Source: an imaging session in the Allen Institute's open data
# VIP cells held down by familiar images, and the moments they break free

VIP interneurons in visual cortex are known for becoming active when a mouse runs. In this mouse, watching pictures it had seen for weeks, running was usually not enough. Most of the thirteen recorded cells could stay nearly silent through a long, steady run. Then, 37 times in an hour, most of them erupted together for two or three seconds. During running, an unexpected variable predicted their activity better than speed and pupil size did: where the eye was pointing.

The cells also changed as the hour passed. Their best-known response in this protocol, a rise when an expected picture fails to appear, was almost absent at first and grew about sevenfold after the first quarter of an hour. Both observations suggest a population that familiar pictures hold under inhibition, and whose activity depends on how easily it escapes.

## The circuit and the experiment

VIP cells, named for the vasoactive intestinal peptide they make, are inhibitory neurons whose main targets are other inhibitory neurons, the somatostatin cells. Somatostatin cells inhibit the dendrites of pyramidal neurons, so active VIP cells tend to free pyramidal neurons to respond. Somatostatin cells also inhibit VIP cells in return. Other work shows that the two classes have opposite preferences: VIP cells favour faint stimuli and are suppressed by high contrast (eLife 2020, PMC7591255). Most VIP cells respond to locomotion even in darkness, but during visual stimulation running excites somatostatin cells too, so the two are not a simple seesaw (eLife 2016, PMC5030095). Only VIP cells were recorded here, so everything said below about their partners is inference.

The cells lay 175 micrometres deep, in layer 2/3 of primary visual cortex, in a male mouse nearly six months old. They carried the calcium indicator GCaMP6f and were imaged 31 times a second. Activity is given as ΔF/F, the percentage rise of fluorescence above its resting level, averaged over the cells unless stated otherwise. That resting level includes a large constant background, so the percentages understate the true changes, most of all in faint cells.

The mouse had been trained to lick when a repeating picture changed. It had met these eight pictures in 27 earlier sessions, but omitted pictures in only three. This was its first passive session of this kind, with the spout withdrawn and nothing to earn. For an hour a picture appeared for 250 ms every 750 ms, with grey in between. The picture changed 353 times and was omitted 178 times. Five minutes of plain grey came before and after, and a short repeated film ended the session. The head-fixed mouse ran on a disc for 29% of the picture hour, at a modest 7 cm/s on average.

## 1. Familiar pictures remove about two thirds of the activity during running

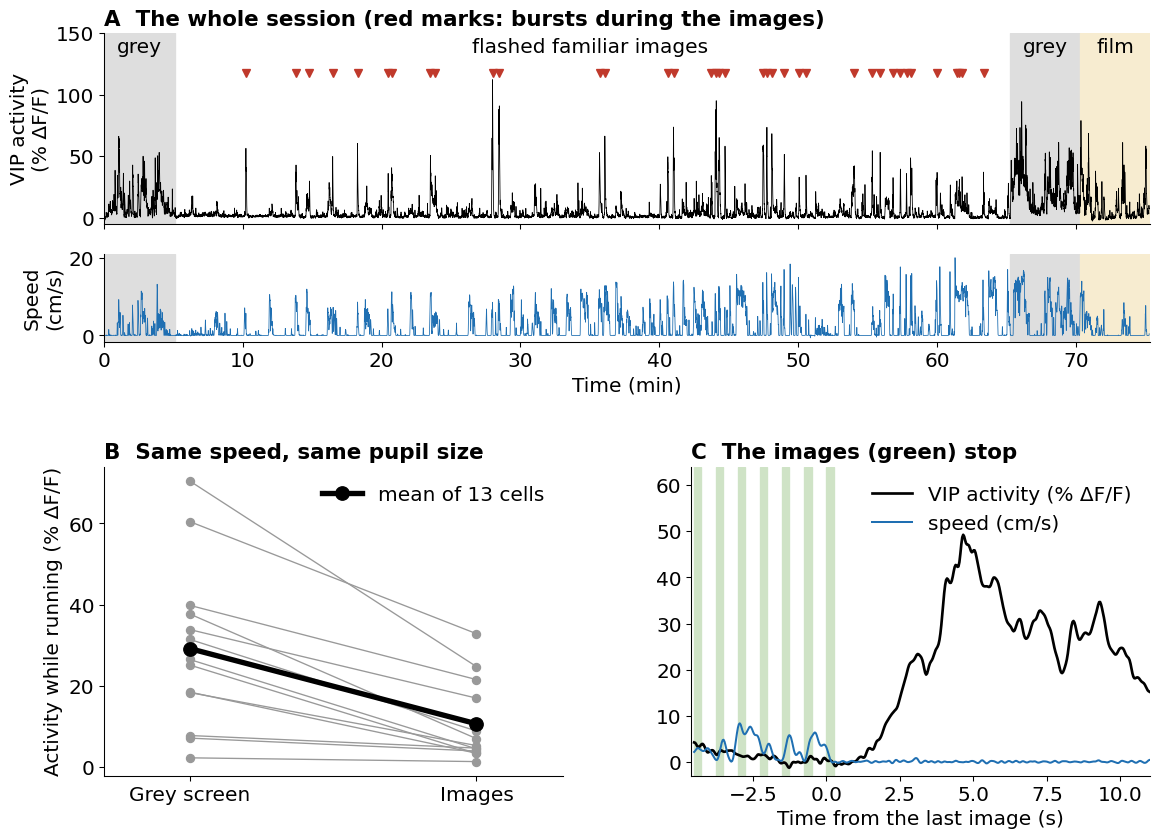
The cells were busy on the grey screen and quiet during the pictures (panel A). Running and arousal do not explain the difference. At matched running speed and pupil size, activity was 29% on the final grey screen and 11% during the preceding twenty minutes of pictures (panel B). At the start of the session the same comparison gave 24% and 7%. All thirteen cells were less active during the pictures in both comparisons. With the mouse standing still, the late comparison was starker, 11% against 1.5%, although early in the session only eight cells showed a difference in this direction.

Each picture acted quickly. In the still mouse, activity crept up during the grey gap and turned down within about a tenth of a second of the next picture. Firing inferred from the calcium signal fell to a seventh of its level at the end of the gap. Eleven cells followed this rhythm reliably. The pattern is the standard one for VIP cells viewing familiar pictures. Novel pictures, which were not shown here, excite them instead (eLife 2020, PMC7043888).

Recovery may be much slower. When the last picture went off, the mouse happened to stop walking and its pupil narrowed. The cells nevertheless climbed from zero to about 45% over nearly five seconds, far above their usual resting level on grey, and then sank back to about 15% (panel C). This is a single event, and two similar surges arose later in the still mouse, but it hints that a half-second gap allows only the very beginning of recovery. That would explain how pictures present for a third of the time can keep the cells down nearly all the time. The probable source of the suppression is picture-driven inhibition from somatostatin cells, although a withdrawal of excitation could look the same.

## 2. The cells escape together, in brief bursts

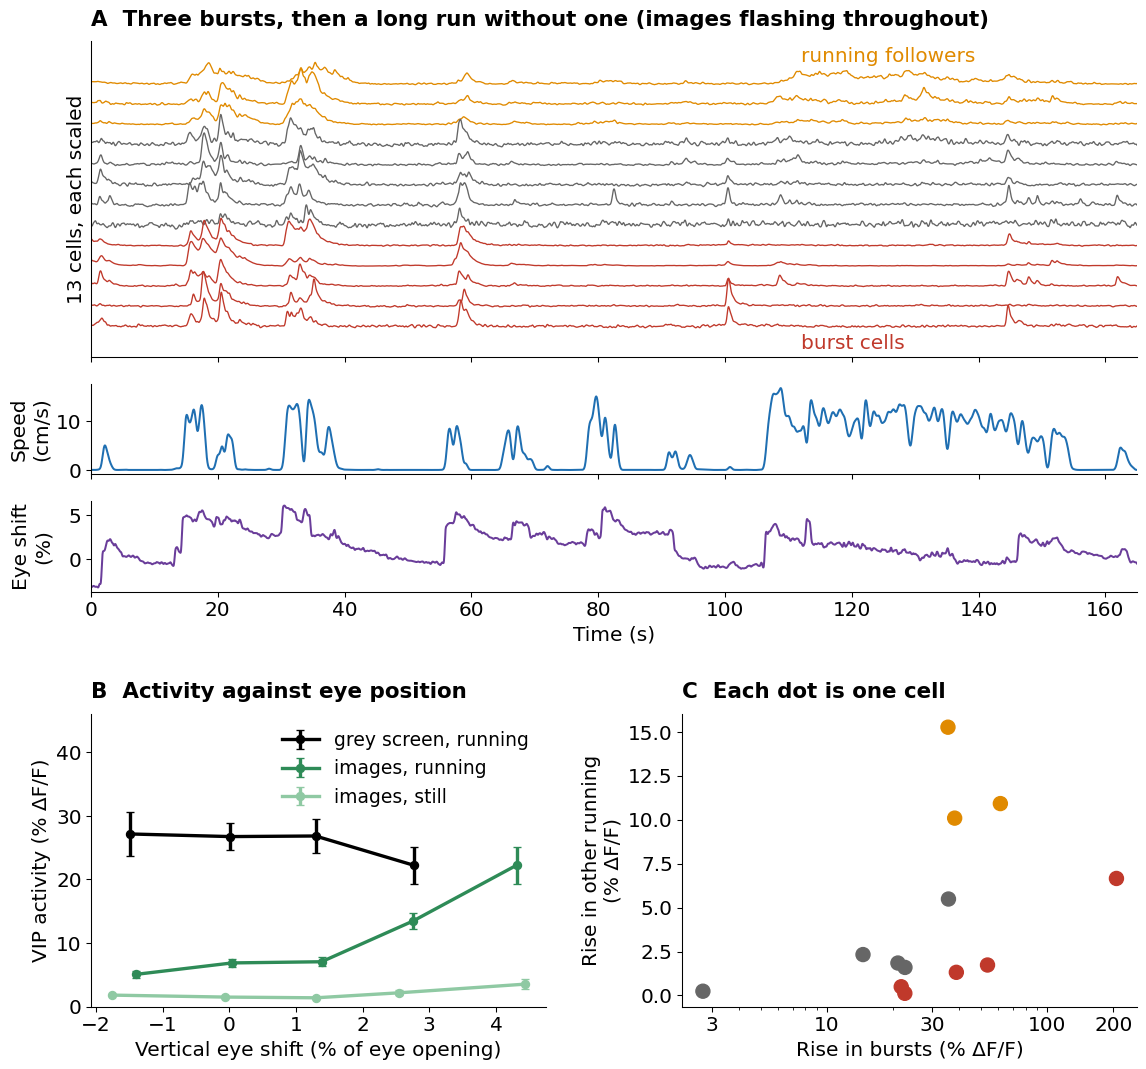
Take a burst to be a peak of population activity above 30%. The 37 bursts had a median height of 50% and lasted 2.5 s at half height. A median of eleven of the thirteen cells took part. Bursts filled under 4% of the picture hour but held 29% of its summed calcium signal. The largest, at 112%, exceeded anything seen on the grey screen. The brightest cell supplied a third of the burst signal. Without it the population followed almost the same time course, but only 21 peaks passed 30%.

Movement was nearly necessary, since 36 of the 37 bursts came while the mouse was moving, typically four or five seconds into a bout. It was far from sufficient. Only 32 of 92 bouts longer than three seconds contained a burst. Panel A shows three short dashes that each recruited the population, three more that did not, and a run of about 45 seconds that left most cells nearly silent. Peak activity varied continuously from bout to bout, so bursts are the top of a wide range and not an all-or-none event. All eight pictures were on screen for at least one burst. Six bursts closely followed an omission, where chance would give about three, so most needed no pause in the pictures.

The bursts were not glow from the surrounding tissue. It brightened by 4% while the cells brightened by 46%, and subtracting all of that background left the bursts in place. Jolts of the brain were a poor explanation too: only 19 of 103 large image displacements coincided with a burst.

Mutual inhibition offers a likely mechanism. In models, VIP and somatostatin cells that inhibit one another can amplify a weak input to VIP cells into a large shift (PLoS Computational Biology 2019, PMC6541306). Once a few VIP cells get ahead, they would weaken the inhibition on all the others. A strong shared input, such as a surge of acetylcholine, could also produce the synchrony.

## 3. Eye position predicts which runs release the cells

The eye often jumped as a run began. The jumps were mainly horizontal, but most also displaced it in the same vertical direction, and it then drifted back over tens of seconds. The vertical displacement was small, a few percent of the height of the eye opening, but the cells were closely related to it. During running, activity was 5–7% with the eye near its usual position and 22% with the eye at its most displaced (panel B above). That is close to the 27% typical of running in front of a grey screen.

Among the third of bouts that began with the greatest displacement, 20 of 31 produced a burst within six seconds. In the middle third five did, and in the lowest third three. The lowest third were also slower, and faster bouts did recruit more activity, but speed does not account for the eye effect. On held-out stretches of running, speed and pupil size together predicted about 6% of the variance in activity, or 18% when their recent history was included. Vertical eye position alone predicted 24%, and both eye axes together 32%. Even with time into the bout, recent eye jumps, lid opening and brain motion added to speed and pupil, eye position raised the prediction from 22% to 35%. Its correlation with activity was 0.43 in the first half hour and 0.42 in the second; time-shifted controls never exceeded 0.17.

The eye did little without the legs. None of 44 eye jumps made without running was followed by a burst, and a displaced eye in a still mouse came with only about 4% activity. Whether the effect needs the pictures is unknown. On the grey screen, activity during running was unrelated to eye position (correlation 0.01), but the eye spent only about 13 seconds of that running displaced far enough to matter. No effect appeared in the 51 seconds of running during the film either, when the cells were already active at 23%.

Two explanations remain, and both are guesses. The shift might move the pictures on the retina so that they drive local inhibition less well. Against this, horizontal shifts were larger yet predicted almost nothing alone. The mouse was not simply shutting the pictures out, because its lids were no narrower during bursts and its pupil still pulsed with each flash.

Alternatively, the displaced eye may mark a particular kind of movement, such as straining to turn the head. Eye jumps in head-fixed mice are known to accompany attempted head rotations (eLife 2021, PMC8747496). The cells might then be receiving a signal about orienting or effort that the running disc does not measure.

## 4. Some cells follow most runs, and others wait for a burst

The cells shared the bursts but behaved differently outside them (orange and red in the figure above). Three "running followers" rose by 10–15% during running outside bursts, which was 18–43% of their own burst response. Together they rose by more than 3% in about three quarters of the bouts that had no burst, including nearly all the long ones. Five "burst cells" rose during such running by less than 4% of their burst response. The other five lay in between. Each cell kept much the same character in both halves of the hour.

The burst cells were not insensitive to running. On the final grey screen, running brought them to 18–60% activity. The pictures all but erased this activity outside bursts, whereas the followers kept part of theirs.

A separate test divided the cells the same way. After the first quarter hour, running more than tripled the followers' response to an omitted picture, from 4.0% to 13.7%. The burst cells answered omissions about equally whether the mouse stood or ran, 7.7% against 9.8%, with no reliable difference. A plausible reading is that followers receive a stronger steady drive from locomotion, while burst cells depend more on release from inhibition. Thirteen cells cannot show whether these are subtypes or the ends of a continuum.

Two individuals stood out (panel C above). The brightest cell was a burst cell: it averaged 207% in bursts, yet rose only 7% in other running. Much of its lead over the others reflects its brightness against the constant background and need not mean stronger firing. A faint cell went its own way, visibly joining only about a fifth of the bursts and giving no reliable omission response. Its largest signal of the session came during the film, at a scene that drove it strongly on only two of ten showings.

## 5. The omission response builds up within the session

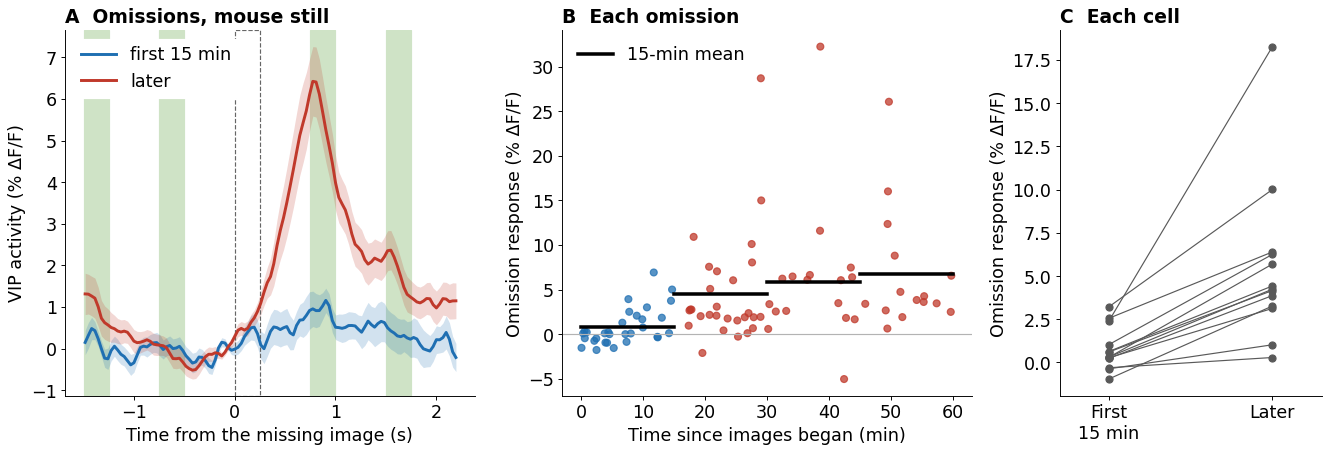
Averaged over the hour, omissions gave the expected result. Twelve of thirteen cells ramped up through the lengthened gap, by 4.9% on average across the population. Activity peaked about 90 ms after the next picture appeared and then collapsed. The response did not depend reliably on which picture was missing.

That average hides a large change. For the 91 omissions during which the mouse stood still, the response in successive quarter hours was 0.8%, 4.5%, 5.9% and 6.7% (panels A and B; green bars mark pictures). It grew gradually from nothing in the first five minutes, and most of the growth was over by half an hour. Its rank correlation with time was 0.60. In the first quarter hour, 6 of 31 omissions produced a rise that stood out from ordinary picture cycles. In the last half hour, 26 of 32 did. All thirteen cells responded more after the first quarter hour than during it (panel C).

The mouse became more aroused over the hour, but this does not account for the growth. Among omissions with similar pupil size, the early response was 0.7% and the later one 6.9%. The focal plane also seems to have drifted over the same period, since some cells brightened and others dimmed. Yet the response grew in both sets: from 1.5% to 8.2% in the brightening cells and from 0.5% to 4.3% in the dimming ones. Nor did everything grow. The small ramp in ordinary gaps stayed near 0.3%, and activity during running stayed at 10–11%.

Over seconds, the evidence for build-up was weaker. Omissions after eight or more repeats of a picture gave 8.3%, against 3.1% after three or fewer. This dependence disappeared in the still mouse, so it may reflect behaviour.

The slow growth might look like a learned expectation, but it need not be one. Electrical recordings in this task indicate that visual cortical neurons ramp straight through an omission without marking the moment the picture was due (Science Advances 2025, PMC12094227). On that view, an omission exposes the first second or so of a slow recovery. My guess is that this recovery starts sooner as the hour goes on, because inhibition wears down or the cells become more excitable. Resting activity on the grey screen did double between the start and end of the session, but mostly in the cells that brightened, so drift could explain that. Because calcium imaging misses weak firing, a moderate change in spiking could appear as a sevenfold one.

## 6. The mouse reacts to picture changes, but these cells barely do

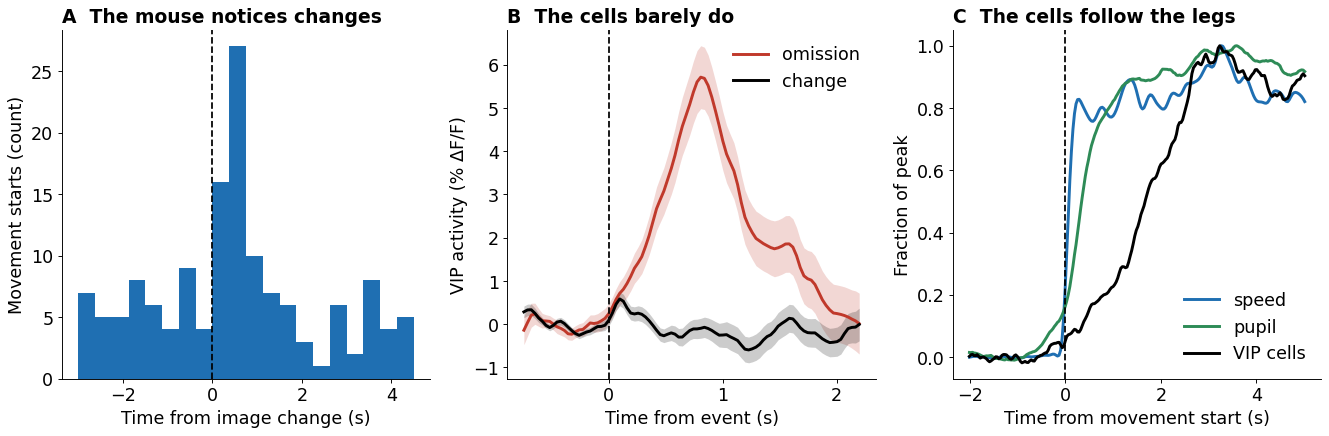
With no reward available, the mouse still noticed changes. When it had been standing for at least three seconds, it began to move within 1.5 s of 31% of changes (56 of 180), compared with 11% of ordinary repeats. The median delay was 0.44 s (panel A). Its pupil widened by about 3% after a change, and widened slightly even when it stayed still. Omissions also set it moving, on 25% of occasions.

The VIP cells barely registered the changes (panel B). Their response differed from that to a repeated picture by 0.1%, with a standard error of 0.15%, and no single cell showed a reliable difference. Two events that stirred the mouse about equally often therefore had very different effects on these cells. They showed no sign of a general surprise signal. A changed picture is still a familiar, high-contrast picture, and presumably recruits much the same inhibition as the one before it.

Nor did the cells' activity before a change predict whether the mouse would move. Changes that set it moving were followed by about 1% more activity, but this became reliable only as the movement began. Across 108 movement starts during the pictures, speed reached half its peak in 0.1 s and the pupil in 0.4 s, while the cells took 1.7 s (panel C). They did stir in the half second before the first step, reliably but by less than 1%. The main rise came later, 9.5% at two to four seconds, and was carried largely by the quarter of starts that led to a burst.

The indicator is unlikely to explain this lag, since inferred firing lagged almost as much. The cells could also respond faster. In 18 starts on the grey screen they rose by 7% in the first second, against 2% during the pictures. Probably the drive from movement arrives promptly, but needs a second or two to overcome inhibition that every flash renews.

## What this suggests about the circuit

In this one mouse, the VIP population was most active when the pictures paused for long enough, or during runs in which the eye was displaced. While the pictures flashed, its activity was a poor readout of running speed, and a poor readout of what the animal noticed. If these cells disinhibit pyramidal neurons as they do in other experiments, then during familiar, unrewarded viewing they did so in two ways: weakly and steadily through a few cells during ordinary running, and strongly through nearly all of them for a few seconds at a time. Recording somatostatin cells and head forces together, while shifting the pictures on the screen, would show whether the bursts begin with what the eye sees or with what the mouse is trying to do.

